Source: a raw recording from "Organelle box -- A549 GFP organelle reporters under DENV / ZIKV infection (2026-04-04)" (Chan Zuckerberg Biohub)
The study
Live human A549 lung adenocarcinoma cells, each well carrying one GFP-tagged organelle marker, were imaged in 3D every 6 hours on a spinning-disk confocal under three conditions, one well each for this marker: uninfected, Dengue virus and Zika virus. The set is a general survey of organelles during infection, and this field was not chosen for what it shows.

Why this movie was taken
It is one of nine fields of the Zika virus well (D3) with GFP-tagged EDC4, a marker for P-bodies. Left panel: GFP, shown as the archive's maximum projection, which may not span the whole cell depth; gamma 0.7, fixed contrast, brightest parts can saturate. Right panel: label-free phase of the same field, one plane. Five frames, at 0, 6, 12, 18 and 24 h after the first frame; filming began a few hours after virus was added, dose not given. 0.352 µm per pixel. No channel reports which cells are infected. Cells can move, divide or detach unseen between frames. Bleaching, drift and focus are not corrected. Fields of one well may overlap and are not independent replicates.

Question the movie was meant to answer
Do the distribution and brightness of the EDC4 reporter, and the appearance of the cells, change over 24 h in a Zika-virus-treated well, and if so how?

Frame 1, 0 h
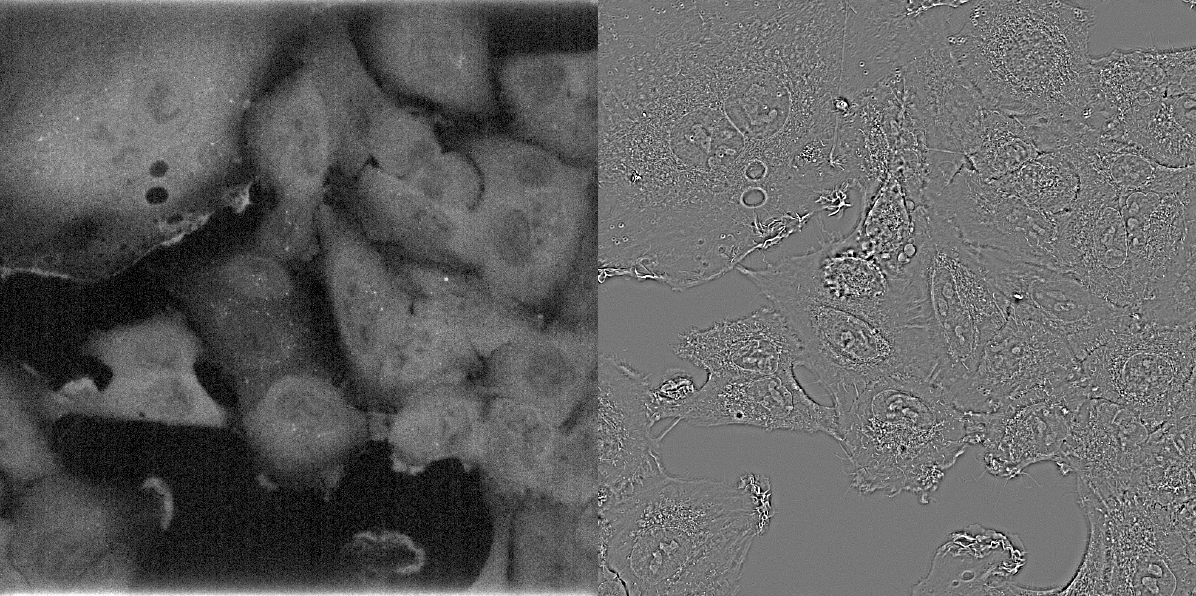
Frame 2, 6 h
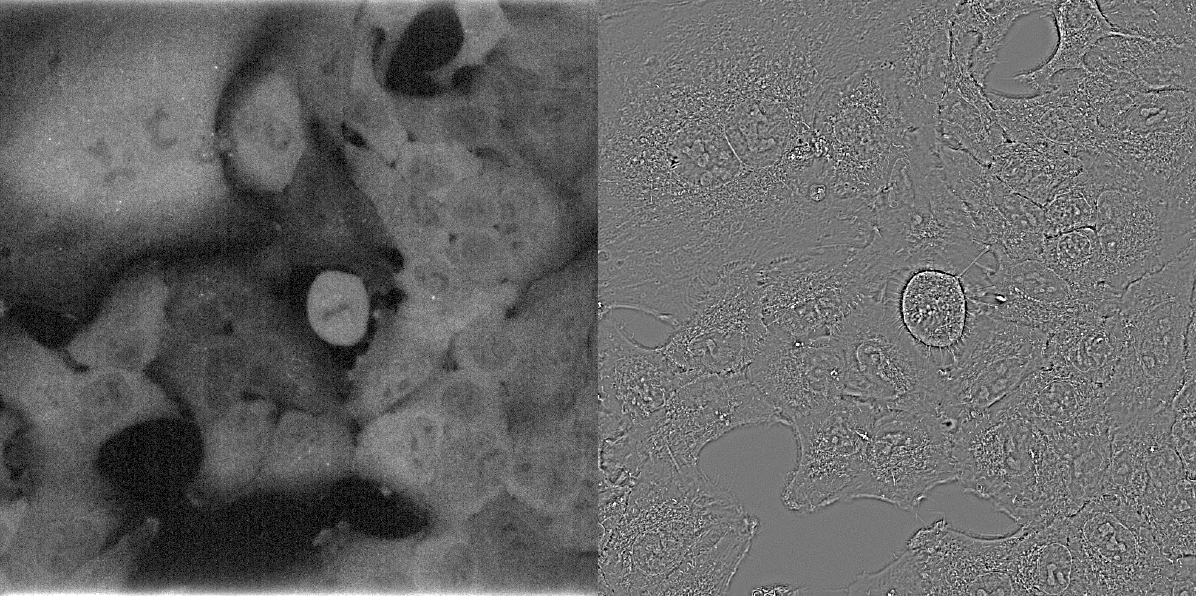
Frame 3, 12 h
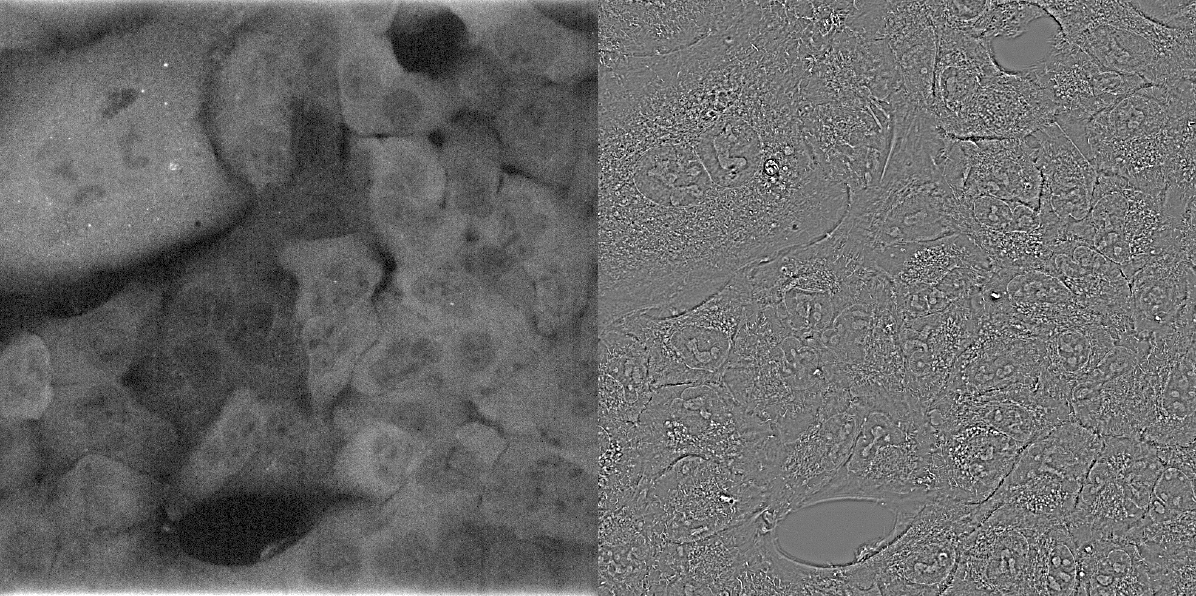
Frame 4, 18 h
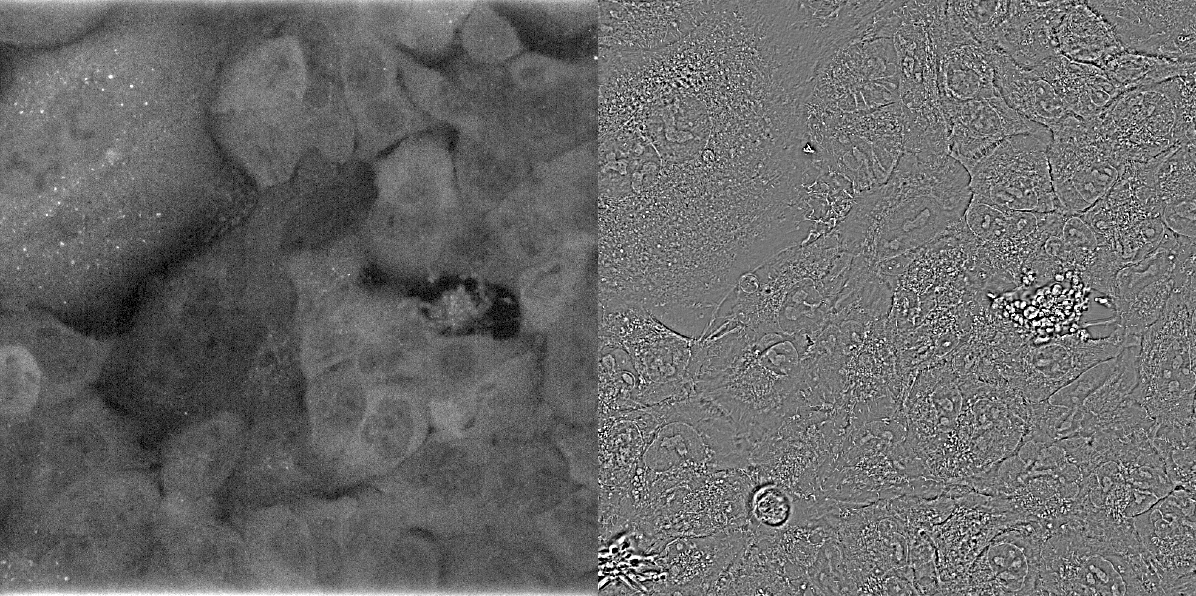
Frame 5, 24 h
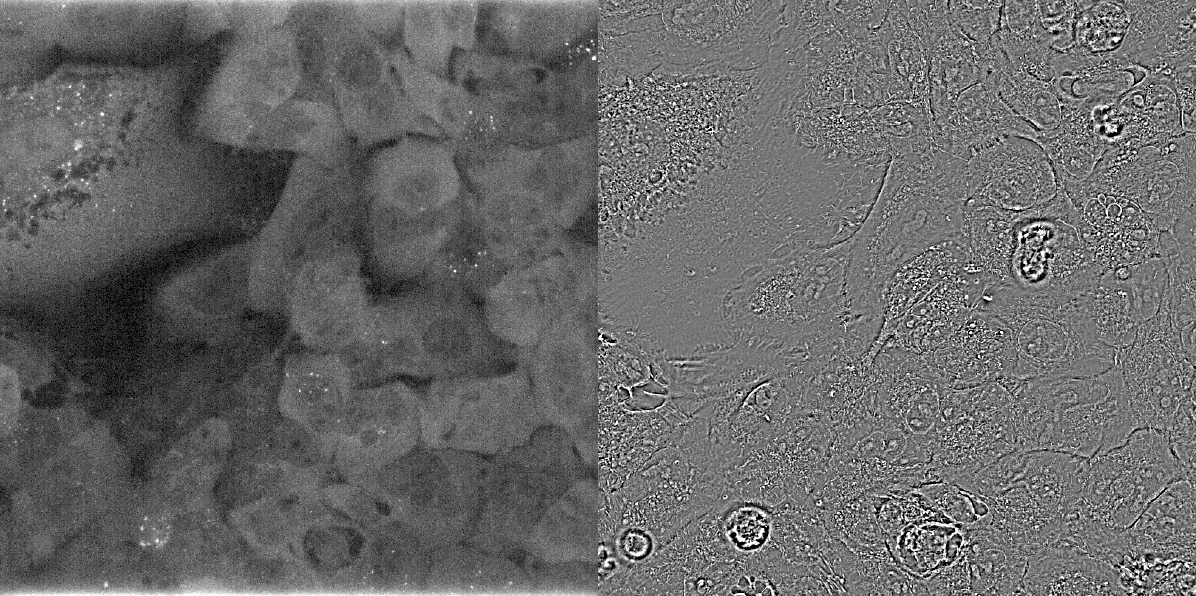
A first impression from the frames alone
Ordered sequence in one giant cell: reporter-poor zone, then many EDC4 puncta, then gathering of granules and vacuole-like holes at the centre. Seen: the cell shows a compact reporter-poor zone beside its nuclei at 12 h and dozens of bright puncta at 18 h. By 24 h puncta and phase-dense granules are packed centrally, fringed by irregular reporter-free holes. Its outer cytoplasm stays spread and filled with diffuse reporter, but is nearly smooth in phase. So the dissolved pool stays spread while particulate cargo gathers. Inference: this fits net transport toward the microtubule centre, or exclusion of organelles from the periphery, rather than simple shrinkage of the cell. P-bodies and lysosomes can both travel on microtubules, so the puncta could be either. Organelle swelling could precede mRNA repression, as expected if membrane stress drives it. Infection, age or polyploid stress are all possible triggers.

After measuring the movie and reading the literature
Giant cell's spots and granules gather centrally
In one giant two-nucleus cell in a Zika-treated well, bright EDC4 spots became more numerous by 18 hours, and by 24 hours spots, coarse granules and reporter-free holes lay around the nuclei inside a smooth outer zone, but the cause is unknown and only this one cell showed it.

What cannot be tested comes first. No channel marks infection, no co-stain identifies puncta, granules or holes, and five frames cannot show transport. The claim concerns one cell; none of the five other movies opened shows the whole pattern.

That cell, with two nuclei, is followed through all five frames. EDC4 puncta inside it number 10, 7, 9, 34 and at least 29, so a rise at 18 h is clear although puncta existed earlier. By 24 h, 26 of 29 lie within 26 um of a nuclear centre, against 21 of 34 at 18 h; the few puncta at 6 and 12 h were already central (6 of 7, 8 of 9). The core becomes coarser in phase, and at matched distance from the nuclei the outer zone loses texture, 22.4 to 16.8 at 100-130 px, while its diffuse GFP barely changes (96 to 91). Fixed windows gave a larger loss (25 to 14-15), but part of that is the cell moving left. The rim was as smooth at 0 and 6 h, though dimmer. The defensible statement is a redistribution between 18 and 24 h, not an unprecedented emptying.

The reported order fails in part. The 12 h reporter-poor patch has no successor at 18 h, and the 24 h holes are separate patches. This does not support organelle swelling preceding mRNA repression.

Could the data processing produce it? General defocus is unlikely, since neighbouring cells keep their phase texture. The GFP is a maximum projection of uncertain depth, so some of the puncta jump could be material entering the imaged depth. The field edge cuts the cell.

Late bright puncta rise in 3 of 3 Zika fields, but also, less strongly, in the one Dengue field, and hardly in two uninfected fields. Counts include dying cells, and early frames of every condition also score highly at lower thresholds. With one well each, this does not show a Zika effect.

The favoured reading is gathering of membranous organelles in a stressed, possibly infected cell. The nearest opened paper, PMC13288479, reports replication membranes gathering near the microtubule centre in Zika- and West Nile-infected A549 cells, with ER and mitochondria shown for West Nile. PMC10754076 shows ER convergence in live Zika-infected HeLa cells without need of microtubules, so the movie cannot choose a mechanism. Displacement of the nuclei during lamella extension, and stress of a giant cell, remain serious rivals. One bright cluster is probably autofluorescent debris; the small puncta are P-bodies by marker only. What is left as new is modest: EDC4 puncta increasing a frame before they and the granules gather centrally, in one cell. Viral envelope and DDX6 stains, with giant cells counted in replicate wells, would test it.

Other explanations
(1) Migration or lamella extension, with nuclei and core displaced left and a naturally organelle-poor lamella left behind. For: the nucleus moves from x about 130 to 85 to 38 px at 12, 18, 24 h while the right edge advances; a smooth rim existed at 0-6 h; much of the fixed-window loss disappears at matched distance. Against: the core coarsens, holes appear, and the smooth zone holds more GFP than at 0-6 h. About 30%; it can coexist with gathering.
(2) Non-viral stress or ageing of a giant polyploid cell. For: abnormal from the start, with discs and some puncta at 0 h; no matched giant cell was found in uninfected fields to exclude it. Against: puncta also appear late in ordinary-sized cells of the Zika fields, though this does not show infection. About 30%, overlapping with (1).
(3) Focus, projection depth or excerpting. General defocus is unlikely, because neighbouring phase windows keep their texture; under 5% for the rim. The GFP is a maximum projection that may miss part of the cell depth, so puncta could enter the imaged depth between 12 and 18 h: about 15% for the puncta jump. Phase is one plane, so thickness changes could alter local texture. The field edge cuts the cell, and one nucleus is largely out of view at 24 h.
(4) Puncta are lysosomal or autofluorescent. One large bright cluster matches a phase-dense ring at 12-18 h and is probably such a body or debris. Small puncta show no consistent phase match. Not decided.
(5) Holes are ER vacuoles, swollen endosomes, or gaps caused by overlying membrane or another cell. Not separable.

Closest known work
Nearest: PMC13288479 (opened, passages read): Zika and West Nile in fixed A549 cells. Replication vesicles gather asymmetrically at the microtubule centre inside a vimentin cage by 24-30 h; ER and mitochondrial gathering shown for West Nile; about 80% of Zika-infected A549 cells had asymmetric vesicles by 24 h. Same: cell line, virus, time range, gathering of membranes. Differs: no EDC4, giant cells or soluble-versus-particulate comparison in the passages returned. Left as new: only the EDC4 puncta timing and the GFP-filled smooth rim, in one cell of unknown infection status.
PMC10754076 (opened, passages read): live ER clusters converge perinuclearly in Zika-infected HeLa cells, reported as independent of microtubules and actin. Differs: ER marker, HeLa, no P-bodies in the passages returned.
PMC9555206 and PMC7697661 (not opened; abstracts): Zika-induced vacuoles in human neural progenitors. Same: vacuoles. Differs: cell type and marker.
PMC5225315 (opened, passages read): Dengue/Zika repress host translation while blocking stress granules; P-bodies only mentioned. It cites Emara and Brinton 2007 (not opened), whose title says West Nile and dengue products interfere with processing body assembly.
PMC12472450 and PMC4996823 (opened, passages read): reviews; the passages returned do not report this.

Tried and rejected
Fixed-window rim comparison: kept only with a warning, because the cell moved; distance-matched bins replace it. A whole-field detector of hole-like dark blobs gave 19, 27, 21 (Zika), 21 (Dengue), 17 and 8 (uninfected) at 24 h, so it is non-specific; holes elsewhere were judged only by eye. Dark spaces at the lower right of ZIKV_3 at 24 h look like gaps or blisters round rounded cells and were not counted as a repeat. Low-threshold puncta counts were dominated by noise. Even at >30, early frames of all conditions score high, so field counts are weak evidence. One empty phase window gave sd 14.7 and another 4.2, so the rim value of 14-15 cannot be called empty. Not run: a significance test on radial position, blind outlines, or a matched giant-cell control, for which no suitable uninfected cell was seen.

